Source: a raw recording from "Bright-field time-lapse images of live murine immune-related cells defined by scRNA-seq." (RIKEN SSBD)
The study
Single live mouse cells were filmed, then isolated by an automated cell picker and profiled by single-cell RNA sequencing, which gave each cell its type. One set covers three cell lines (T cell, leukemia, hematopoietic progenitor); another covers primary blood CD4+ T, CD8+ T and B cells.

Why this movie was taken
It is one of many recordings collected to pair label-free images with a sequencing-defined cell type; it was not chosen for any event and may be uneventful. The cell was assigned to the leukemia line; the three lines were imaged as a mixture (inferred from the file name). No treatment or control is recorded; medium, temperature and substrate are unknown. Greyscale bright field, Nikon Ti2-E, 20x, one focal plane; brightness is optical contrast and depends on focus, not a reporter. 30 frames, 1 min apart, 0 to 29 min. The field is a 32 x 32 µm crop, enlarged 4x (0.08 µm per pixel as shown), with fixed contrast. The crop appears re-centred on the cell in each frame (inferred), so travel cannot be read and neighbours or debris may shift. Any other cell in view is of unknown type.

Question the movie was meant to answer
What do the shape, outline and internal texture of this cell look like over 29 min, and do they change?

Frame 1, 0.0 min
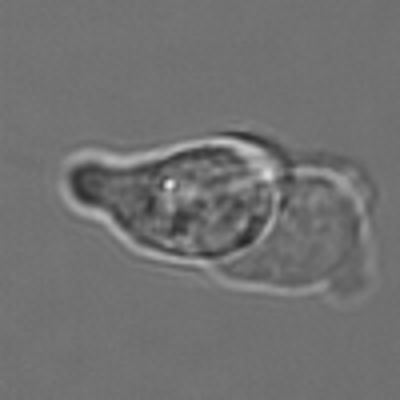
The subject is a mouse leukemia-line cell, a blood-derived cell whose shape is set by a thin actomyosin cortex under the plasma membrane. In related white cells, local actin assembly pushes out protrusions while myosin tension rounds or constricts the body; where the cortex weakens or detaches, internal pressure can inflate a bleb. Contrast here comes from refractive differences among membrane, nucleus, organelles and granules, so the movie probes how outline and internal texture behave over half an hour before sequencing-based identification.

At the start the cell is polarised rather than round: a body about 10 µm across tapers into a blunt, nearly granule-free extension, giving roughly 17 µm in length. The extension could be a leading pseudopod or a trailing uropod; one frame cannot give direction. The body is densely textured, probably with nucleus and organelles packed together, and holds one small refractile granule, perhaps a lipid droplet or vesicle. The continuous, sharp edge suggests an intact membrane.

Against the opposite end lies a pale, smooth-textured lobe with its own rim and a faint outer bulge. It may be a partly overlapped neighbour, possibly swollen or dying, or a large bleb or thin spread region of this cell. Whether the two move together should help decide.

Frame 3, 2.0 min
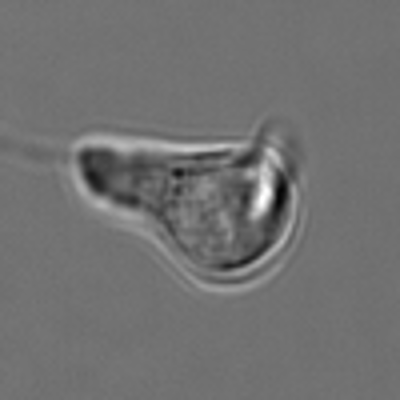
The cell is drawing its body forward into the pale lobe, which now looks like its own thin front rather than a swollen neighbour. Against the fine background texture, which stays fixed in the field, the front limit keeps the same place from 0 to 2 min while the rear tip advances about 7 µm, so thick, granular cytoplasm fills ground the sheet had covered. By 1 min the lobe is a narrower, folded sheet with a curved ridge; by 2 min a rounded margin replaces it, with a small upright flap and a strongly refractile fold. That sequence fits a lamella that held its ground while the rear contracted, probably by myosin, its spare membrane ruffling or being absorbed. A separate cell moving away is less likely, but not excluded.

The tapered end persists and trails a faint thread, clearer than at 0 min and probably a retraction fibre, membrane still stuck to the substrate. Because this end is the one being pulled up, it is probably a uropod, with the front at the folding end.

The granule's bright-to-dark switch probably reflects a change in height or focus, not loss of contents. The intact outline and quick reshaping suggest a living, motile cell.

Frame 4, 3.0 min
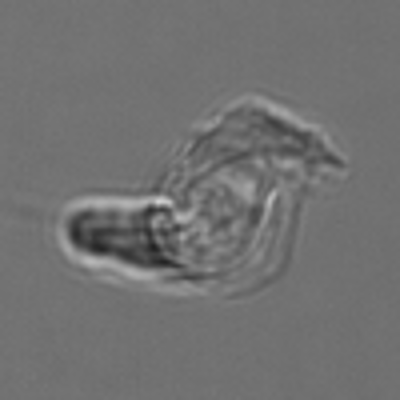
The cell has pushed out a new front, spreading a broad, thin lamella within a minute from the side where the small flap stood. Its tip lies about 5 µm beyond the previous front limit while the rear end barely moves, so cell length grows from about 18 to 23 µm. The new sheet is roughly 12 µm wide, with a ruffled edge drawn out to a point. This speed fits a burst of branched-actin assembly, probably with new adhesion to the substrate; having first brought its rear up, the cell now protrudes, two phases of a crawling cycle.

The body has flattened too: its strong rim and refractile fold have largely given way to fine curved lines, leaving a rounded, mottled region about 7 µm across, probably the nucleus with overlying organelles. A focus shift alone is unlikely because the rear stays thick and highly refractile, set off from the body by an abrupt step. That contrast strengthens the uropod reading, with myosin probably keeping the rear contracted. The trailing thread is fainter, perhaps detaching or out of focus.

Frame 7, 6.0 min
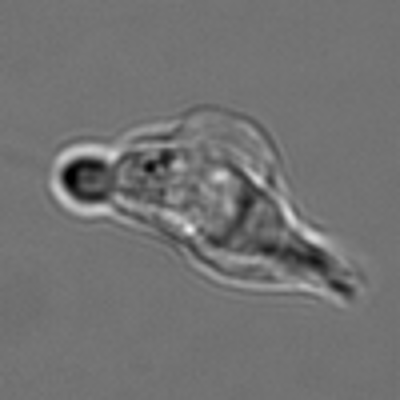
The cell loses its front and slides backward, toward its own tail, before extending again. At 4 min its front sheet has crumpled into folds and blurred ruffles, probably lifted off the substrate, and the whole cell has moved about 11 µm tailward against the fixed background. By 5 min it has slid roughly another 13 µm and swung around its tail, its front compacted into a rounded body with a thin crescent of lamella. Recoil along a stretched rear tether after front detachment could explain so fast a retreat; drag by the medium or a disturbance of the dish is also possible. At 6 min the cell is about 26 µm long and recovering ground, with a tapering, ridged process and a smooth, thin lobe on one flank, probably competing protrusions.

The uropod shortens from about 9 to 5 µm and rounds into a knob behind a narrow neck, as expected if myosin squeezes cytoplasm forward. Dark granules now lie between this neck and the probable nucleus, matching the organelle-behind-nucleus order known in many crawling leukocytes (PMC12307229). The trailing thread is clear again at 5 min, so its earlier fading was probably focus rather than detachment.

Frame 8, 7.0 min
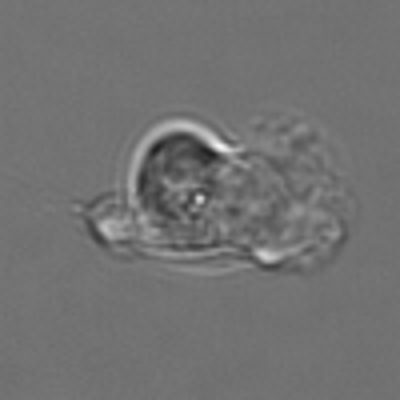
The cell has pulled its rear forward and redistributed its thick cytoplasm within a minute: the knob-and-neck uropod is gone, its rear limit has advanced about 8 µm, and a steep dome about 8 µm across now bulges from one flank of the rear body. Its strong rim marks a thick, rounded region, while granular contents and a bright granule argue against a fresh, organelle-free bleb. Myosin contraction has probably driven cytoplasm out of the rear knob, with the dome forming where the cell adheres less or its cortex yields. The knob swinging forward and swelling is also possible.

Beside the dome, a low, pointed tail remains with a faint thread at its tip, so the rear link probably persists although the tail itself has moved and lost its bulk.

At the front, the margin now lies about 5 µm farther on, but the ridged process has given way to a broad, thin, mottled sheet, and the cell has shortened to about 21 µm because the rear moved more. The previously smooth lobe has apparently become part of this uneven margin, which favours actin-rich ruffling over a lasting bleb there.

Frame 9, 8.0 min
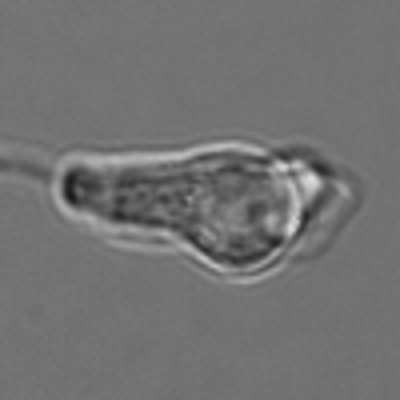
The cell has drawn its sideways dome back into a single long axis, rebuilding a thick uropod at the same end within a minute. The rear is now a cylinder about 5 µm wide with a blunt tip, widening forward into an 11 µm body. Cortical myosin tension has probably squeezed the side bulge in and channelled its cytoplasm along the cell. The loss of rear bulk at 7 min was therefore temporary.

Dark granules again fill the space between the tail and the rounder, probably nuclear region, restoring the organelle-behind-nucleus order. A steep rim now follows both flanks, so the cell body is probably thicker and less spread than before.

At the front, the cell has replaced its broad mottled sheet with a smaller, angular, smooth lamella about 5 µm deep, with a refractile fold at its base, as expected from partial withdrawal and ruffling. A thicker, blurred strand now meets the rear tip. It is probably a stretched membrane tether lying out of focus, though its far end is outside the crop.

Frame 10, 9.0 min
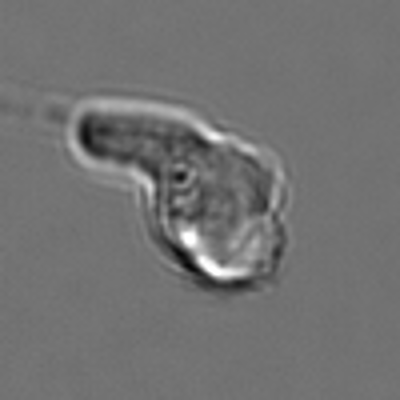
The cell is bending and turning: it keeps its contracted rear but swings the bulk of its body to one side, giving up the straight axis of 8 min. The uropod remains a blunt cylinder about 5 µm wide and now meets the body at a sharp concave angle. End-to-end length drops from about 24 to 20 µm as the angular lamella is withdrawn and the rear is drawn forward. In its place, the front carries a low, scalloped margin and a strongly refractile band along the flank on the inside of the bend, probably a thick fold or upturned ruffle. Losing the old front while another side becomes active would turn a crawling leukocyte, and against the fixed background the cell body has indeed shifted about 5 µm obliquely, toward the side of the bend, rather than straight ahead.

The tail looks less granular, and a ringed, dark-centred granule now sits just behind the probable nucleus. Myosin squeezing may have moved organelles forward, though focus could also hide them. The rear tether persists, fainter and more broken, so attachment there has probably not been lost.

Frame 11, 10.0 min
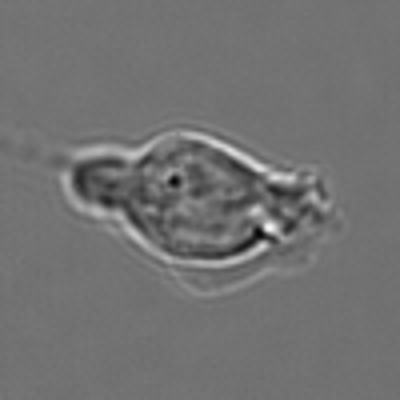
The cell has straightened again within a minute, bringing tail, body and front back onto one axis, so the bend at 9 min now looks more like a brief swing than a lasting turn. The body is a smooth spindle about 11 µm across with a steep, continuous rim on both flanks, as expected if cortical tension has rounded and thickened it. The uropod has shortened to about 5 µm behind a shallow neck, probably as myosin pushes cytoplasm forward, and the faint tether remains at its tip.

The front has rebuilt opposite the tail as a crumpled cluster of small, strongly refractile ruffles about 5 µm long, probably actin-rich folds. A very thin, smooth lamella also fringes the front and the flank that carried the thick fold. That fold may have flattened into this sheet, though a new protrusion is equally possible. The dark-centred granule stays in the rear half of the body, so this cargo kept its place through the reshaping.

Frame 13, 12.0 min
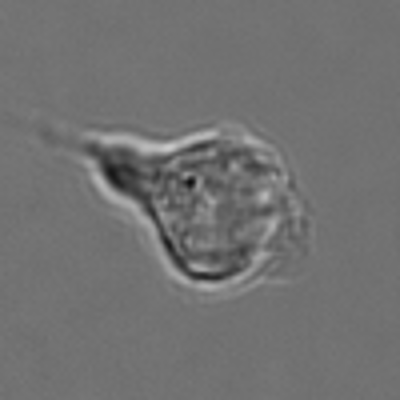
The cell is swapping its narrow, crumpled front for a broad one, first with its rear nearly still and then with the rear drawn up. By 11 min the ruffle cluster and thin side lamella are gone, and the cell has fanned into a wedge with a front about 15 µm across, a smooth, steep edge and one drawn-out corner. Cytoplasm has probably flowed forward into this widened front, with the ruffles folded back or absorbed. By 12 min the corner has been withdrawn into a rounded, steep-rimmed flank, probably by cortical tension, and a thin, frayed fringe about 2–3 µm deep lines the front, probably renewed actin ruffling.

The rear tip moves less than 2 µm in the first minute and about 3.5 µm in the second, while changing from a blunt knob to a cone that tapers into the tether, as expected if a still-attached thread drags on it while contraction pulls it forward and the cell shortens to about 18 µm. At 11 min a smoother, rounded, probably nuclear region sits ahead of two granules near the neck, supporting the earlier organelle order. One granule remains clear at 12 min; the other may simply be out of focus.

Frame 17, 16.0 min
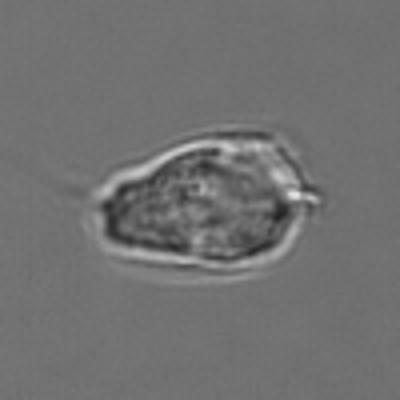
The cell crawls about 15 µm in four minutes, running through several front types while emptying its uropod into the body. By 13 min the frayed fringe gives way to a few parallel, finger-like ridges, and the cell stretches to about 21 µm. By 14 min a broad, folded ruffle rises from one flank beside a straight, pointed margin, probably from branched-actin bursts with poor adhesion. By 15 min these sheets are gone, replaced by a smooth, blunt lobe about 6 µm wide. That could be a pressure-driven pseudopod or a contracted front, but its internal texture argues against an empty bleb.

The rear cone persists to 14 min, then merges into a broad, rounded end with a thick, beaded tether, probably because myosin drove cytoplasm forward and left stretched membrane behind. By 16 min the cell is a compact oval about 17 by 11 µm, with a small angular lamella and a short refractile fold in front. Only a faint tether stub remains, so it may have released, or simply left focus. The cell travels tail-last throughout, on the oblique course it took at 9 min: the rear bulk is transient, while the front–rear axis endures.

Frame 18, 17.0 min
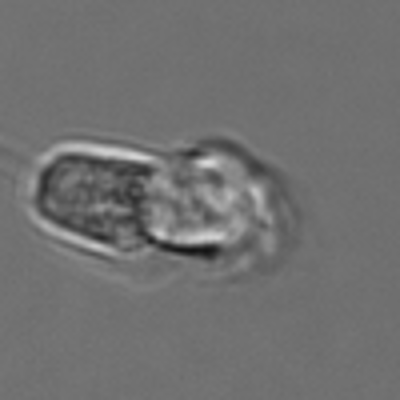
The cell has split its compact oval into two mechanically different halves within a minute, lengthening from about 18 to 21 µm. Most of that length comes from the rear, which has slid about 3 µm back toward the tether while the front limit gains only about 1 µm. The rear is a blunt, granular, steep-rimmed cylinder about 9 µm long, as expected if cortical myosin tension has re-formed a bulky uropod. Ahead of an abrupt step, a rounded, mottled region about 8 µm across has reversed rim contrast, so it probably lies at a different height; it may hold the nucleus. A similar step at 3 min suggests a recurring state, with a contracted rear and a flatter or differently raised front. Division is unlikely, because no mitotic rounding preceded the step.

At the front, blurred, curved ruffles about 3–4 µm deep replace the small angular lamella, which fits renewed actin assembly in a poorly attached sheet. A small ringed granule sits just behind the step, keeping the earlier organelle order.

A faint thread again extends beyond the rear, so the tether's apparent loss at 16 min was probably focus rather than release.

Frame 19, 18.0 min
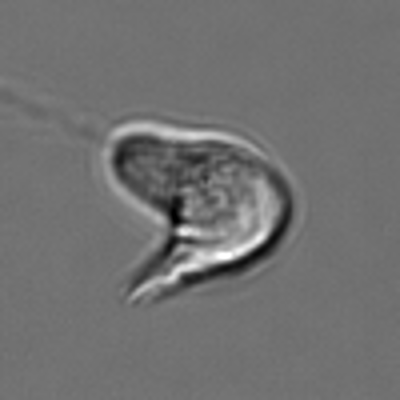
The cell has dissolved the two-part shape of 17 min and bent around one flank, shortening along its main axis from about 21 to 15 µm. Its front gives up ground: the front limit falls back about 8 µm while the rear stays within about 2 µm, so this is a collapse of the poorly attached front toward a held rear. Granular cytoplasm now runs continuously from rear to body on the outer flank, and the abrupt step survives only as a short crease at the notch. This further weakens the idea of division. The uropod is a smaller, rounded knob, probably because myosin pushed its contents forward.

At the front, a smooth, strongly refractile arc has replaced the blurred ruffles. It continues around the inner side of the bend into a folded, pointed process about 6–7 µm long that sweeps rearward. The tip lies several micrometres outside the ground the cell covered at 17 min, so it is not simply a corner left stuck in place. The loosened front membrane swept sideways, or a new side protrusion, would fit better.

The original tether is clear again beyond the knob, supporting focus rather than release as the reason it faded at 16 min.

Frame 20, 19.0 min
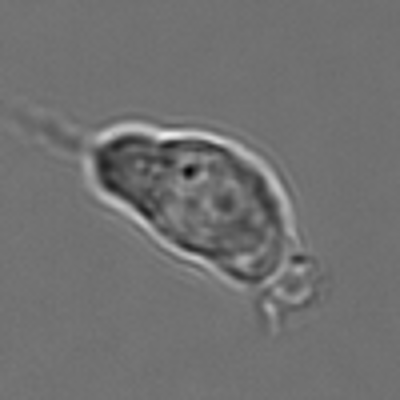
The cell has straightened and taken in its sideways process within a minute, returning to a single axis with the same rear. The rapid loss of that process argues against a lasting second tail and fits loose, ruffled membrane being pulled in, probably by cortical contraction, although its withdrawal itself fell between frames. The body is now a smooth, steep-rimmed spindle about 19 by 10 µm, as expected if cortical tension has rounded and thickened it.

At the front, the cell has replaced its broad refractile arc with a small looped ruffle about 3–4 µm across and a short filament beside it. The filament could be a ruffle edge or a remnant of the withdrawn process.

A shallow notch marks the uropod neck, with small vesicles behind it and a sharp dark granule just ahead. Rounded dark spots farther forward may be nucleoli, which would place the nucleus mid-body. The tether remains, blurred, at the rear.

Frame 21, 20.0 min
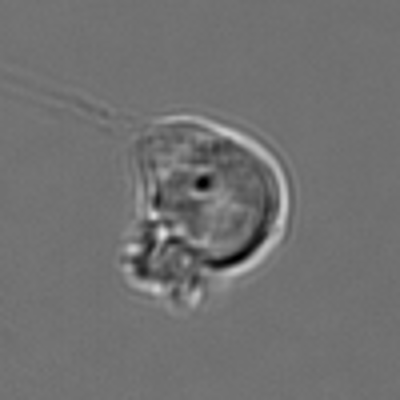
The cell has emptied its uropod and rounded up within a minute, and its protrusive activity now sits on a flank. The 19 by 10 µm spindle has become a body about 12 µm across: the rear margin moves up about 3–4 µm while the opposite margin holds its place, probably because myosin drove rear cytoplasm forward. A steep, strong rim still bounds the side opposite the tail, while the former rear has a weak edge with several parallel lines, probably thin, folded membrane left as its bulk moved out.

The small front loop is gone. A crumpled, strongly refractile cluster about 7 µm wide projects from the flank instead, consistent with actin-rich ruffles and a turning front, though the old front could have swung around with the body. Small blebs could contribute, but a similar cluster at 10 min vanished within a minute, so this alone is weak evidence of dying.

The tether now extends as two fine, parallel lines for at least 12 µm, so the rear link persists. The dark granule now lies near mid-body without having moved: it keeps its place to within about 1 µm while the rear closes up behind it.

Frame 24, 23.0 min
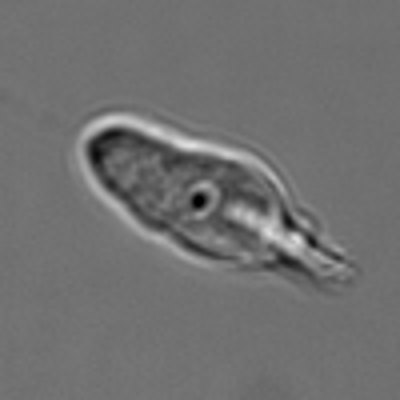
The cell has abandoned its side-directed activity and rebuilt the original front–rear axis in three minutes, so the possible turn at 20 min did not last. It makes almost no headway in the first minute, then crawls about 10 µm away from the tether by 23 min. By 21 min the flank ruffles have shrunk to one smooth, blurred lobe, while a small loop appears opposite the tether. By 22 min only a pointed corner with a short spike remains on that flank, probably a retracting, still-stuck edge, and a broad, folded ruffle grows at the front. This orderly withdrawal further weakens the dying-bleb reading.

The rear edge is flat at 21 min, bulges into a rounded knob by 22 min, then becomes the blunt uropod of a spindle about 24 µm long at 23 min. The dark granule sits near the rear edge at 21 min but mid-body afterwards, having moved about 7 µm forward while the rear edge moved less, so it was probably carried with cytoplasm streaming toward the new front.

The front now tapers into a ridged process about 7 µm long, probably the ruffle folded lengthwise. The tether is beaded, then barely visible; release or defocus could explain that.

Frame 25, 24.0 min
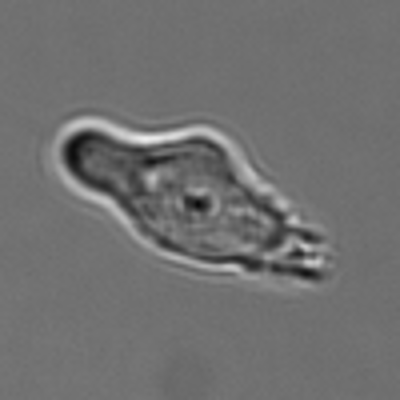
The cell is crawling forward while squeezing its rear into a narrower uropod. Against the fixed background, tail and front both advance about 5 µm in this minute, so overall length stays near 24 µm while the bulk gathers farther forward. The smooth spindle of 23 min, about 8 µm wide toward the rear, now has a blunt knob about 5–6 µm across, joined by a concave flank to a roughly 10 µm-wide body with a new shoulder. Myosin contraction around the rear has probably moved cytoplasm forward, matching what protrusion gains in front. A short dark line and bright spot inside the neck may be cortex folding as it constricts.

At the front, the cell has replaced its single ridged process with two or three short, roughly parallel ridges and ruffles, about 4 µm deep. Actin-rich membrane may have unfolded and split, though a fresh set of protrusions is also possible.

The dark granule remains mid-body but looks wider and less sharp, perhaps from motion or defocus. No clear tether is visible behind the smooth rear rim, which makes release more plausible, but its earlier reappearances argue for caution.

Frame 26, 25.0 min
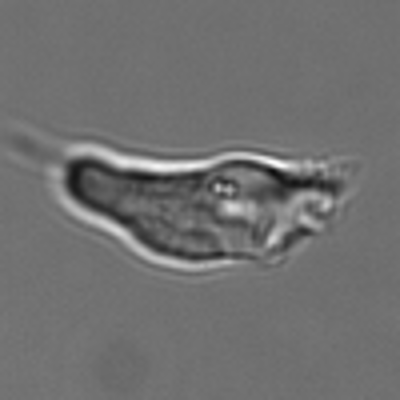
The cell is smoothing out its constricted rear while rebuilding its front, and it advances about another 5–6 µm at a nearly unchanged length of about 23 µm. The knob and shoulder of 24 min have merged into a club that widens evenly from a blunt tail to a body about 8 µm across. Cortical tension has probably spread along the flanks, letting cytoplasm even out. The dark crease in the neck is gone, which fits a temporary fold.

At the front, a curled, strongly refractile ruffle inside a thin, pointed sheet has replaced the parallel ridges, probably actin-rich membrane spreading and folding back. The rim weakens there, so this part is thinner than the rear.

The dark granule has apparently become a pair of bright spots with a dark surround, slightly farther forward and near one flank. A height change or two adjacent vesicles could explain this.

A thick, blurred tether again extends from the tail, so its absence at 24 min was probably defocus rather than release.

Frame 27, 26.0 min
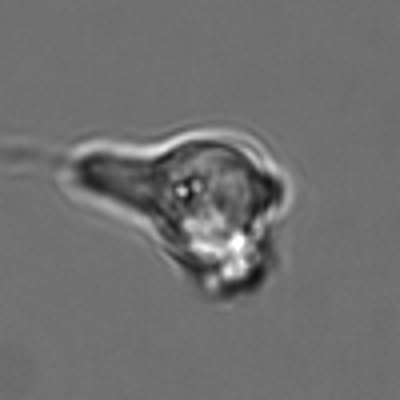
The cell has pulled its rear forward and gathered its bulk into a rounded body, while its protrusive activity now sits on one front flank. Length falls from about 23 to 17 µm because the tail tip advances about 9–10 µm in the minute but the front only about 4 µm. The even club becomes a body about 10 µm across, behind which the uropod narrows to roughly 4–5 µm. Myosin has probably squeezed rear cytoplasm forward.

The cell has lost its thin, pointed front sheet. A thick, strongly refractile cluster about 7 µm wide bulges from the flank, probably the curled ruffle swept sideways and crumpled, or a new set of actin-rich folds. A small blunt knob remains opposite the tail. Small blebs could contribute, but similar clusters at 10 and 20 min soon disappeared, so neither dying nor a lasting turn can be inferred.

The paired bright spots are now more clearly separated, favouring two vesicles. They lie just ahead of the neck, behind a mottled, probably nuclear region, in keeping with the earlier organelle order. The tether persists at the tail.

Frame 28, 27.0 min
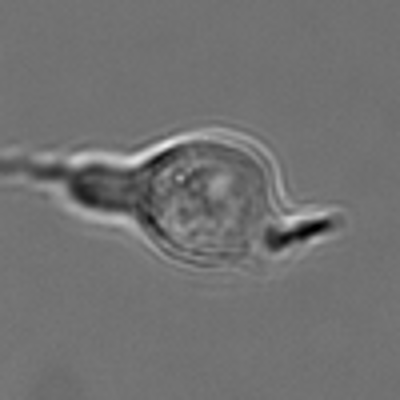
The cell has slipped back about 4–5 µm toward its tail within a minute, leaving a single narrow process at the front and lengthening from about 17 to 22 µm. The process is about 6 µm long and less than 2 µm wide. Its tip keeps nearly the same place as the front at 26 min while body and rear retreat, so it is probably front membrane still attached to the substrate and drawn out as the body recoils. A newly pushed-out actin spike is less likely. The flank cluster is gone, and its quick loss again fits ruffling better than dying blebs.

The body is now a rounded, evenly mottled region about 11 µm across, and its rim has thinned toward the front, with fine parallel lines along the formerly ruffled flank. It has probably flattened there, much as at 3 min, although focus may contribute. The uropod has changed from a taper to a short cylinder behind a sharper neck, consistent with myosin constriction. One vesicle of the pair stays bright just ahead of the neck; the other has faded, perhaps by leaving focus. The tether is thicker and beaded near the tail, so the rear link persists and could be what pulled the cell back.

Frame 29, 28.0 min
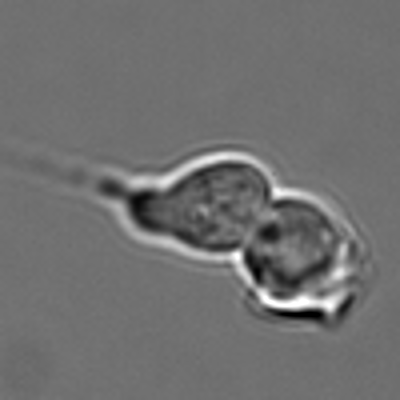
The cell moves forward again and has pinched into two lobes within a minute. Its rear advances about 7 µm and its front limit about 5 µm, recovering the ground lost at 27 min. A waist about 5 µm wide separates a granular, steep-rimmed rear lobe about 7–8 µm across from a rounder front lobe about 7 µm across, while overall length stays near 20 µm. Cortical myosin has probably tightened around mid-body as cytoplasm pushed forward, and constriction rings of this kind are known in other crawling lymphoid cells. Cytokinesis is unlikely without prior mitotic rounding, and the front lobe's internal texture argues against an empty bleb. A newly arrived overlapping cell is less likely, since no neighbour was close at 27 min.

At the front, the cell has replaced its narrow process with a strongly refractile fold along one flank and small ruffles around the lobe, probably the same membrane spread and folded back.

A bright vesicle remains in the rear lobe, and a dark body about 1.5 µm across sits just ahead of the waist. The nucleus cannot be placed confidently. The uropod has become a short taper, and its tether persists though mostly blurred.

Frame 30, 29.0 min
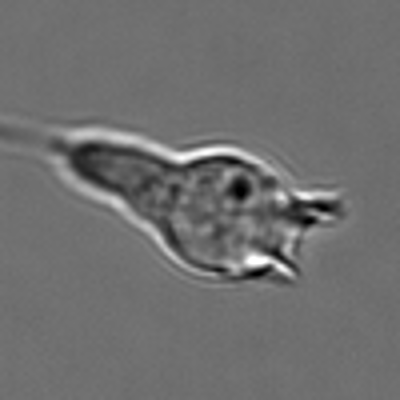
The cell has opened its waist, poured much of the rear lobe forward and surged about 11–12 µm ahead within a minute, its largest forward step in the movie. The deep pinch of 28 min is now a shallow neck between a tapering uropod, about 9 µm long and 4–5 µm wide, and a single mottled body about 10 µm across. Tail and front both advance by more than 10 µm, so myosin has probably squeezed the rear while the ring relaxed and the rear link gave or stretched. This reversal makes cytokinesis still less likely.

The dark body, if the same one, now lies several micrometres ahead of the neck and looks sharper, still about 1.5 µm across. Small granules cluster around the neck, behind a region that may hold the nucleus.

At the front, the cell has replaced its long flank fold with two ridged processes about 4 µm long, joined by a thin concave margin, probably a folded, actin-rich sheet.

The tether persists, blurred. Over 29 min the outline and front changed minute by minute while the cell crawled some 60 µm net, tail last and with an intact edge, as expected of a living, motile leukocyte-like cell; shape in any single frame is therefore a poor signature of this cell.

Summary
This leukemia-line cell crawls like a leukocyte: a short-lived front, probably actin-driven, works with a contractile rear, probably myosin-driven. Although the crop follows the cell, fine background texture fixed in the field shows about 60 µm of net travel in 29 min, tail last. At 0–2 min the body moves up into a thin lamella that holds its place; at 3 min a new one spreads. The cell then slides about 24 µm tailward by 5 min as its front crumples, and afterwards advances, usually by 1–9 µm per minute. Two smaller setbacks come at 18 min (front collapse, about 8 µm) and 27 min (body slips back 4–5 µm). The front alternates among sheets, ruffles, ridges and blunt lobes. The rear repeatedly empties and re-forms: uropod lost to a dome at 7 min, rebuilt at 8 min, merged into an oval at 16 min, emptied at 20 min and restored by 23 min. Bends or side-directed ruffling at 9, 18, 20 and 26 min are short-lived, although the course does swing some 40° at 9 min. The body pinches at 28 min, then surges 11–12 µm. A tether marks the rear intermittently throughout.

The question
The movie answers clearly for shape and outline, and partly for texture. The cell is polarised, about 15–26 µm long, with an apparently intact edge, a blunt or tapered rear and a thin, ruffled front. Shape changes every minute (compare 0, 8, 17, 24 and 29 min), while the front–rear polarity lasts. The interior stays mottled and granular: granules often lie near the neck, behind a probable nucleus (6, 8 and 29 min), as in other crawling leukocytes (PMC12307229). Apparent texture varies, as at 17 min, but one focal plane cannot separate organelle movement from height changes. Two other leukemia cells of the set also move and ruffle with an intermittent rear thread, while one progenitor and one T cell mostly stay compact and move little; so few cells cannot show which features are specific to leukemia.

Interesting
1. The cell moves sharply backward, toward its tether, when its front crumples (3–5 min) and again at 27 min, when a narrow process stays where the front had been. The tether could store tension and recoil the cell once front grip fails. The displacements are measured; the cause is a guess, and flow or a disturbance of the dish could explain the first. A wider field, membrane dye and laser cutting of the tether would test it.

2. The cell keeps its front–rear polarity through side excursions and even when the uropod empties (7–8 and 20–23 min). Rear identity may therefore outlast rear shape. I am fairly confident of the pattern, not its cause. Myosin and actin reporters, and ROCK inhibition, would test whether contractility holds the axis.

3. The cell forms an abrupt mid-body step at 17 min and a waist at 28 min, each gone or shallow a minute later. The waist precedes the largest forward step, but the 17 min step precedes a front collapse, so a ring that pushes cytoplasm or nucleus forward is only one possibility. The 28 min pinch is clear; the 17 min step may be partly height. Imaging every few seconds with nuclear dye and a myosin reporter would show whether a ring forms and which way it moves.

